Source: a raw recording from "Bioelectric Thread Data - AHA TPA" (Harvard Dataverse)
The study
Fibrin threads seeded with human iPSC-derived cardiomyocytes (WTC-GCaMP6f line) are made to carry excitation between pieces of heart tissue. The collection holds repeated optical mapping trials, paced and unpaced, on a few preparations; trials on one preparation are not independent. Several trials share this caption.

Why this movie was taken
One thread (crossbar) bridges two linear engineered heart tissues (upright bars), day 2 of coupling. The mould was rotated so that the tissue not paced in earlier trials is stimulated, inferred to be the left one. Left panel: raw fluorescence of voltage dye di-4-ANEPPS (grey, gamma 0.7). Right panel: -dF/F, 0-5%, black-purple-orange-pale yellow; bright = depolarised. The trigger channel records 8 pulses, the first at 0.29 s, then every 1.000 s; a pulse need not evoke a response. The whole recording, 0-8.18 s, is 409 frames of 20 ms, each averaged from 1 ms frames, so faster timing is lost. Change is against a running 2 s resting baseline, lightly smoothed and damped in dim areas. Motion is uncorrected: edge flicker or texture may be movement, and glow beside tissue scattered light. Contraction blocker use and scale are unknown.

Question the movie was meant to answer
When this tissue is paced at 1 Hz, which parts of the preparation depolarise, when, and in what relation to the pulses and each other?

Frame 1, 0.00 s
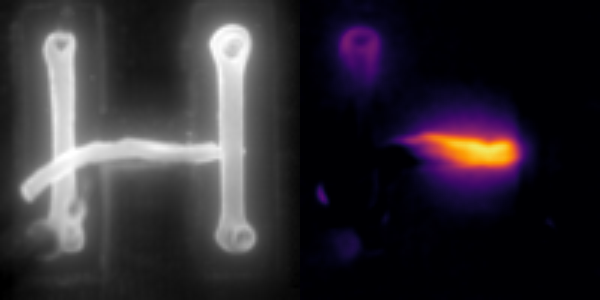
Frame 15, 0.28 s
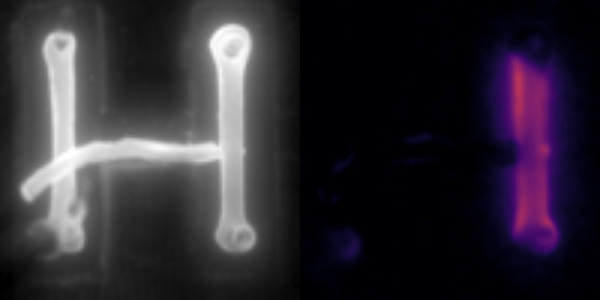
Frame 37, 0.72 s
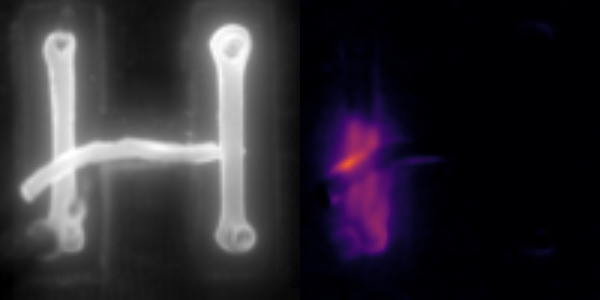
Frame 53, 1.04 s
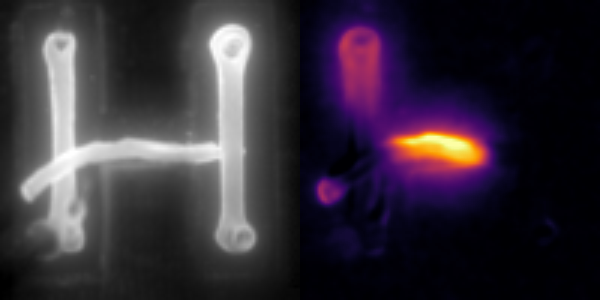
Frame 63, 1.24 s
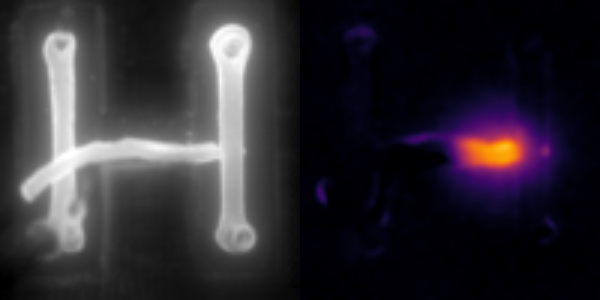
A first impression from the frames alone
Grouped 3:2 Wenckebach-type capture of the left tissue at 1 Hz: short delay, longer delay, missed pulse. Frames: left-tissue beats begin near 0.5, 2.4, 3.5, 5.4 and 6.5 s. They follow the pulses at 0.29, 2.29, 3.29, 5.29 and 6.29 s by about 0.2, 0.1, 0.2, 0.1 and 0.23 s. The pulses at 1.29, 4.29 and 7.29 s have no left beat, and the last miss was predicted beforehand. Both the 1.9/1.1 s interval alternation and the delay order repeat. Inference: cells near the electrode recover slowly and the stimulus is close to threshold. Conduction beyond the start site saves only about 0.04 s after long rests, so most of the changing delay must arise at or before the visible start site. Another 1 Hz trial of this preparation with steady capture argues against a fixed rate limit of the muscle. Only two full cycles plus partial ones are seen.

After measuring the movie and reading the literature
Paced heart strip skips pulses in repeating groups
In two of four recordings of one preparation stimulated once a second, a strip of lab-grown human heart muscle answered later and later and then missed a pulse, in groups, while in the two later recordings it answered every pulse.

What cannot be tested here comes first: stimulus strength was not recorded and the unpaced trials were not opened, so why capture fails is inference.

What is seen is firm. In trial 052 the left tissue answers 5 of 8 pulses given once a second: 0.135-0.137 s after the pulse that follows a miss, 0.231-0.260 s after the next, then not at all. Raw fluorescence changes by about 2% after each captured pulse and by at most 0.10% after each missed one. The running baseline, smoothing and 20 ms averaging could not create this.

A 3:2 group has only one increment, so 053 is the better test. There delays climb 0.196, 0.219, 0.259 s, miss, reset to 0.123 s, then climb to 0.304 s, with 7 of 8 pulses captured. So 2 of 4 trials at 1 Hz show groups. In 054 and 055 all 16 pulses capture at 0.12 s, and at 0.5 Hz all four do. All come from one preparation. Against a tidy account, the increments in 053 do not shrink, the interval-delay correlation is partly arithmetic, and the intervals that miss and capture touch when the two movies are pooled.

The weak step lies at or before the visible start area. Conduction beyond it changes by only 0.04-0.05 s. The start area itself can fire sooner: at 1.5 Hz it answers 12 of 12 pulses about 0.45 s after its previous onset. The same 0.88 s interval gives a 0.192 s delay in 053 and 0.12 s in 054/055, so something at the entry changed. On delayed beats the onset also spreads more slowly across the start area (rho 0.84, n=12), but it spreads fast in 054/055 at that interval. A weak stimulus or poor contact fits; a poorly coupled hidden stump fits nearly as well. An entrained pacemaker is less likely but not excluded; the right tissue did start one beat of 052 at its own upper end.

An additional comparison: at 1.5 Hz in 056 the thread misses 2 of 12 left beats after lengthening lags, so block can also arise at the tissue-to-thread step.

Wenckebach grouping is long known, including site-dependent stimulus-to-response lengthening in a patient (PMC9319595). The record does not report it here. This is a clean new example of a familiar behaviour. It warns that missed beats in these trials can arise at the stimulus rather than in the thread.

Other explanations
1. Hidden weakly coupled tissue between electrode and start area (conduction Wenckebach, not stimulus latency), about 30%. For: even secure captures take 0.12 s; spread across the start area lengthens with delay in 052+053 (rho 0.84, n=12). Against: no activity seen ahead of the start area, though it may be out of view or dim. Spread is also short (10-16 ms) in 054/055 at 0.88 s, so it is not set by rest alone.
2. Spontaneous left pacemaker entrained by the pulses, about 7%. For: iPSC cardiomyocyte spheroids show N:M locking (PMC12900431). The right tissue can start on its own: in 052 one of its beats begins at the upper right (6.01 s) before the thread wave enters. Against: at 0.5 Hz there are only four left beats in 8 s, each 0.12-0.13 s after a pulse. Unpaced left tissue unchecked.
3. Fixed refractory limit of the left muscle, under 3%: 12/12 capture at 1.5 Hz, 16/16 in 054+055.
4. Free-running rhythm unrelated to pulses, under 2%: 12 of 12 left beats in 052+053 fall 0.12-0.30 s after a pulse, with resets after misses.
5. Processing artefact, under 2%. The running 2 s baseline, smoothing and 20 ms averaging cannot remove a 2% action potential lasting 0.3 s or shift onsets by 100 ms; raw fluorescence shows the same misses. A drifting bright speck does not carry the rhythm. Faster or very dim local responses could be lost.
6. Block by returning excitation from thread or right tissue, under 3%: no retrograde left activity seen at misses.

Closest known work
Nearest, PMC9319595 (opened, passages read): during His-bundle pacing, stimulus-to-QRS time at one lead site lengthened from 252 to 456 ms at 90 BPM, and was fixed at 68 ms from a second lead placed more distally. Same: Wenckebach-like stimulus-to-response delay that depends on the stimulation site. Differs: a patient, attributed to AV-node capture, no optical map. Left as new: the optical record of such grouping at the entry of a human engineered heart strip, and its absence in later trials.
PMC12900431 (opened, passages read): optogenetically paced human iPSC-cardiomyocyte spheroids with N:M locking. Same: cell type and ratios. Differs: forcing of a spontaneous oscillator.
PMC7523067 (opened, passages read): speculates that delayed recovery and slow conduction limit stem-cell graft coupling; no Wenckebach.
PMC6301915 (opened, no match for Wenckebach or latency; abstract): tissue geometry alters stimulus threshold and refractory period; no grouping reported there.
PMC11604727 (opening only): group beating known since Luciani, 1873. From memory, untested: Wenckebach responses from slow recovery of excitability in single guinea-pig myocytes.

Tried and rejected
Local response after missed pulses: ROI mean shows no rise (-0.019 to -0.047%; single pixels 0.20-0.27%, noise or speck). Activity ahead of the start area: none seen. A faint lower-left glow before some pulses as a pacemaker: inconsistent and does not predict capture. My draft statement that the right tissue follows every left beat is withdrawn: one right beat in 052 starts at the upper right first. My draft statement that spread takes 14-17 ms after long rests holds for 052/053 only; 051 gives 15-23 ms. Activation-time maps in 056 are unreliable outside the start area. One spread value in 054 (-111 ms) discarded as a failed crossing.

